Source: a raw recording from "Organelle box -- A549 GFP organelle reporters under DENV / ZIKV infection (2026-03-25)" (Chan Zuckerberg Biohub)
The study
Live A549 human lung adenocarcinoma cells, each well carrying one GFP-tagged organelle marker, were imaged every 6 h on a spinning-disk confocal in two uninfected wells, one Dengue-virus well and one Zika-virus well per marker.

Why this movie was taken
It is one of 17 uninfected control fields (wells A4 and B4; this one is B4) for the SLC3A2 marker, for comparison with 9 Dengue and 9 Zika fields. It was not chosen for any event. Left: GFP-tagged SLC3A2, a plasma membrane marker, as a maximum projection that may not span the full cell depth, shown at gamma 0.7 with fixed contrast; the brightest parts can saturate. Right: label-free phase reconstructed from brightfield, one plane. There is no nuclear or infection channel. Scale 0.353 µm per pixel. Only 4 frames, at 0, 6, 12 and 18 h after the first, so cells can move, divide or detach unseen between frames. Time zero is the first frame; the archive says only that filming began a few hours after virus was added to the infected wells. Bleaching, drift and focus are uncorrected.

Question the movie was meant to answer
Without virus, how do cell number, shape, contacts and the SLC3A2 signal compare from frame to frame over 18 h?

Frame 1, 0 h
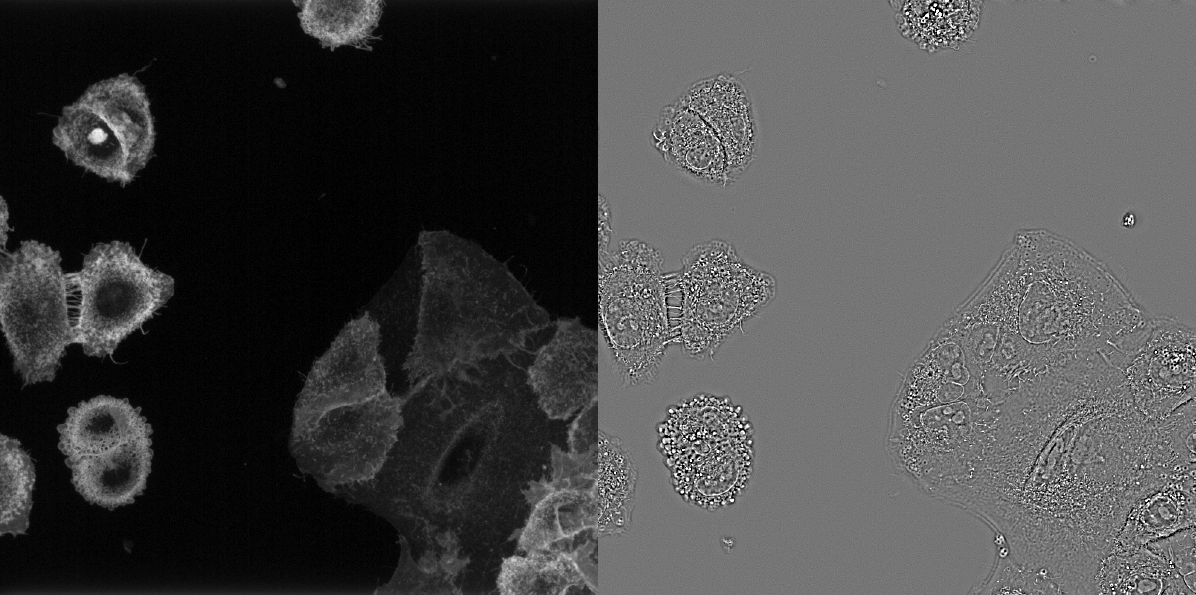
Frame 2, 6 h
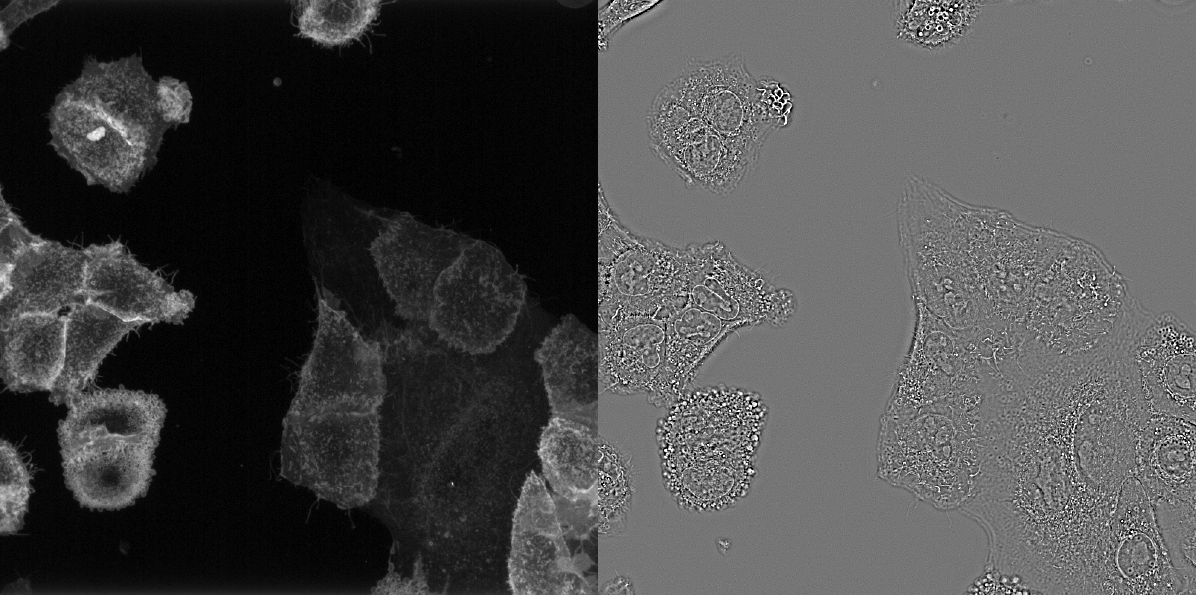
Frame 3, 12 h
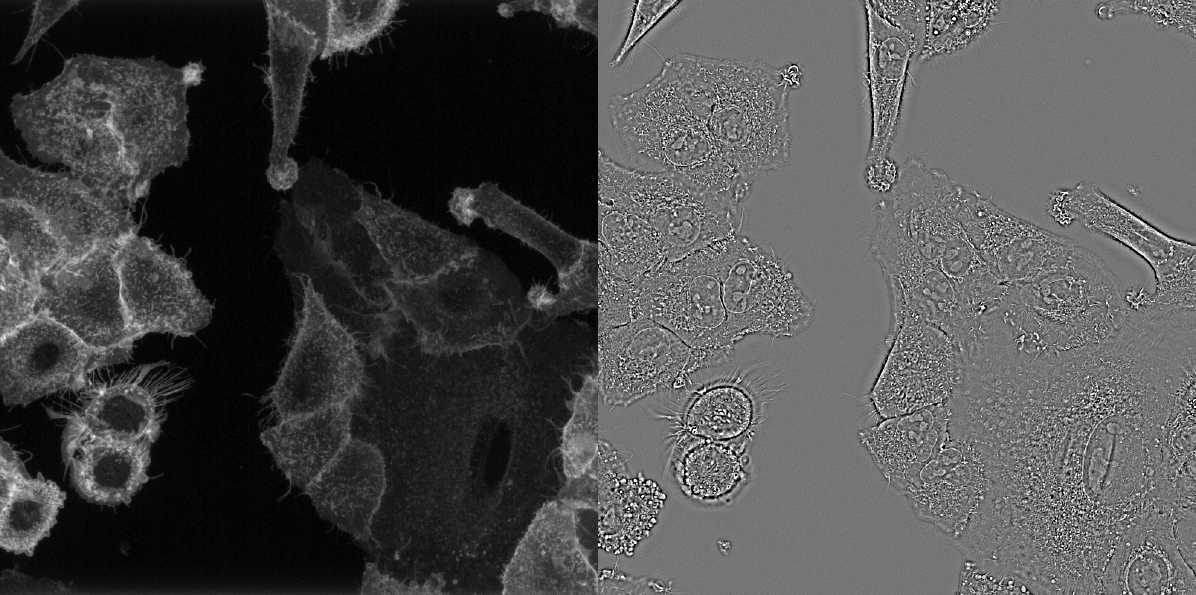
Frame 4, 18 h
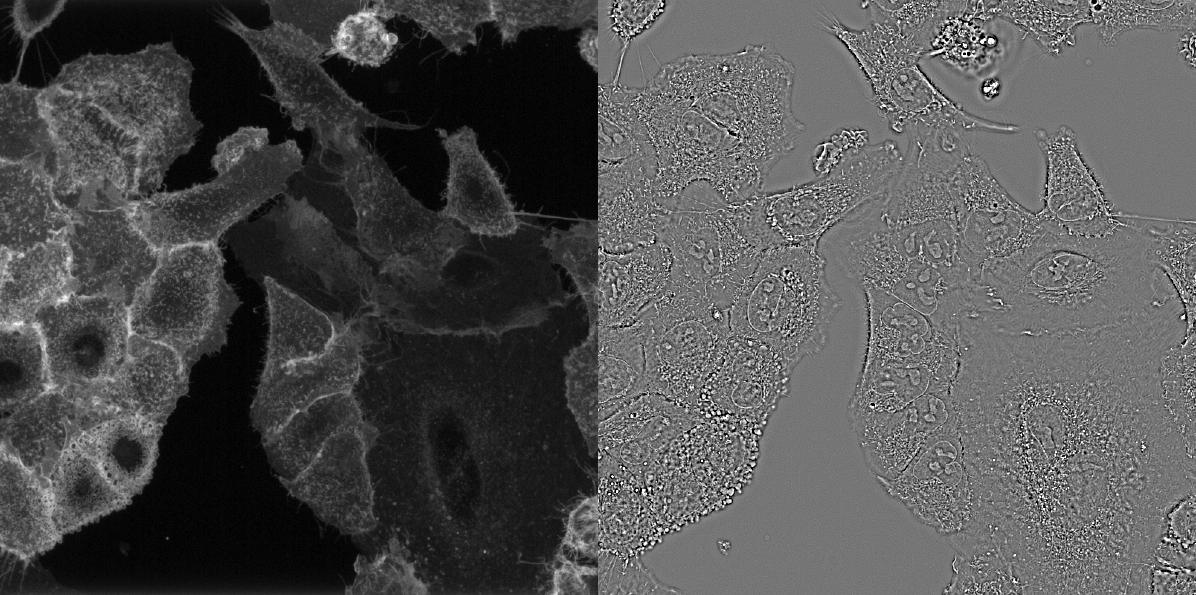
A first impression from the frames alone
Cell borders convert both ways: strands become a continuous border in one group while a continuous border turns into a comb of strands in the nearby pair. At 0 h the lower neighbours are joined by a ladder of SLC3A2-positive strands, and by 6 h a continuous bright border lies there. The upper pair does the reverse. Its border is one sharp line at 0 and 6 h, a dark slit lies beside the interrupted line at 12 h, and at 18 h fine parallel strands span part of it. This pair is also flattening and gaining contact with the group below. Flattening, or pull from the new neighbours, may therefore be peeling an established contact into discrete adhesion points even as the sheet closes. The strand ladder would then be a two-way intermediate, and a single frame could not tell contact formation from separation. SLC3A2 binds β-integrins, but whether it acts at these strands is unknown.

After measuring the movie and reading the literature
Comb of strands lies mostly over a nucleus
In the single pair of uninfected lung cancer cells said to show a cell border peeling into strands, most of the comb lies over one cell's nucleus rather than in an open gap, so these four frames do not show a contact turning back into a ladder of bridges, although a small local opening is not excluded.

The tests this claim needs, a z-stack with junction markers and frames minutes apart, cannot be run here. What follows rests on one ladder and one comb, each seen in one frame.

At 0 h the lower two cells are joined by a genuine ladder: about 14 strands, visible in GFP and phase, with slots falling to 4.3 where glass reads 0.7. By 6 h about four cells occupy that area. A speckled line lies near the old gap, but the brightest borders are others. Closure is plausible; division or arrival of cells is not excluded, and one frame cannot show whether the ladder was forming or stretching apart.

The upper pair carries the new part of the idea. At 18 h a bright line persists with strands on its lower side. That line is unbroken, but this does not prove a sealed contact: the right rim of the truly open ladder is nearly as continuous (0.92 against 0.99). Brightness in the dark pocket (17.7) exceeds four open-gap samples (1.2 to 9.5), yet projections inside attached cells can be as dim as a gap. The better evidence is position. With three hand-drawn outlines, 73 to 83% of the dark comb area lies over the lower cell's nucleus, seen in phase, so most of it is cell body and not a gap between cells. The comb also has only one sharp rim, where the ladder has two. Against this, the comb's south-east end lies off the nucleus, and lines there show in phase, so a small local opening remains possible.

The best reading is surface relief beside a persisting contact, about 60%; partial opening about 25%. Because GFP is a maximum projection of uncertain depth, surface ridges and true bridges look alike, and the projection alone could create the appearance of a ladder. Six-hour gaps likewise allow unrelated borders to look like a conversion. Cause, including flattening, pull from neighbours or an integrin role for SLC3A2, is untested.

In four other movies, two uninfected, I saw no traceable border become an open ladder. A Zika field shows a bright border followed by a smooth slit beside a bright rim, the nearest analogue.

The record says no paper accompanies the data. The general idea is in print: in endothelium, fingers perpendicular to the junction appear as a border retracts and vanish as it re-extends (PMC2845098), and adhesion zippers precede contacts (cited in PMC5868805). What would be new is only the marker and cell line, and the conversion itself is not shown.

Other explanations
1) Partial opening: the top, or the south-east end, of the contact opens into tethers while the rest holds. For: perpendicular strands; south-east end off the nucleus; the slit in ZIKV_1 after a bright border. Against: most of the strip lies over the nucleus; one sharp rim. About 25%. 2) Full peeling into discrete adhesions, the first reader's account. For: strand appearance; an unbroken rim is compatible with it (ladder rim 0.92). Against: 73-83% nuclear overlap; no sharp second rim. About 7%. 3) The neighbour's edge overlapping the lower cell with filopodia lying on top. For: strands spring from the line; filopodia lie over a neighbour in the DENV field at 6 h. Against: strands run into dorsal texture. About 8%. Lower group: closure of the ladder is plausible, but division or arrival of cells making new borders fits equally.

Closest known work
PMC2845098 (opened) is nearest: in HUVEC, fingers orthogonal to the border appear when one cell border retracts and disappear when it extends back; the authors write of 'dynamic inter-conversion between linear and discontinuous AJ' and test stress-fibre tension. Same: the two-way idea. Differs: endothelium, p120/VE-cadherin markers, 1 min frames. PMC5868805 (passages opened): introduction cites keratinocyte filopodia forming 'adhesion zippers' that mature into contacts; same for strands preceding a border, different cells and markers. PMC4661603 (not opened): tensile punctate Focal Adherens Junctions; no test of strands here. PMC3879186 (not opened): CD98hc associates with certain integrin β tails. Left as new: only the marker and cell line, in one pair, with the conversion itself unproven.

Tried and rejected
Border continuity was first taken as strong evidence for a sealed contact; the fairer control, a rim of the open ladder, scores 0.92, so that argument is withdrawn. My earlier ladder control ran through the gap, not along a rim. Comb spacing does not separate the two structures: 1.5-2.2 µm (ladder) against 1.7-3.1 µm (comb), depending on the line. Floor intensity is not decisive. The drift check did not lock on one object, so drift is unmeasured; arguments use relations within a frame. One search was refused for lack of quota.

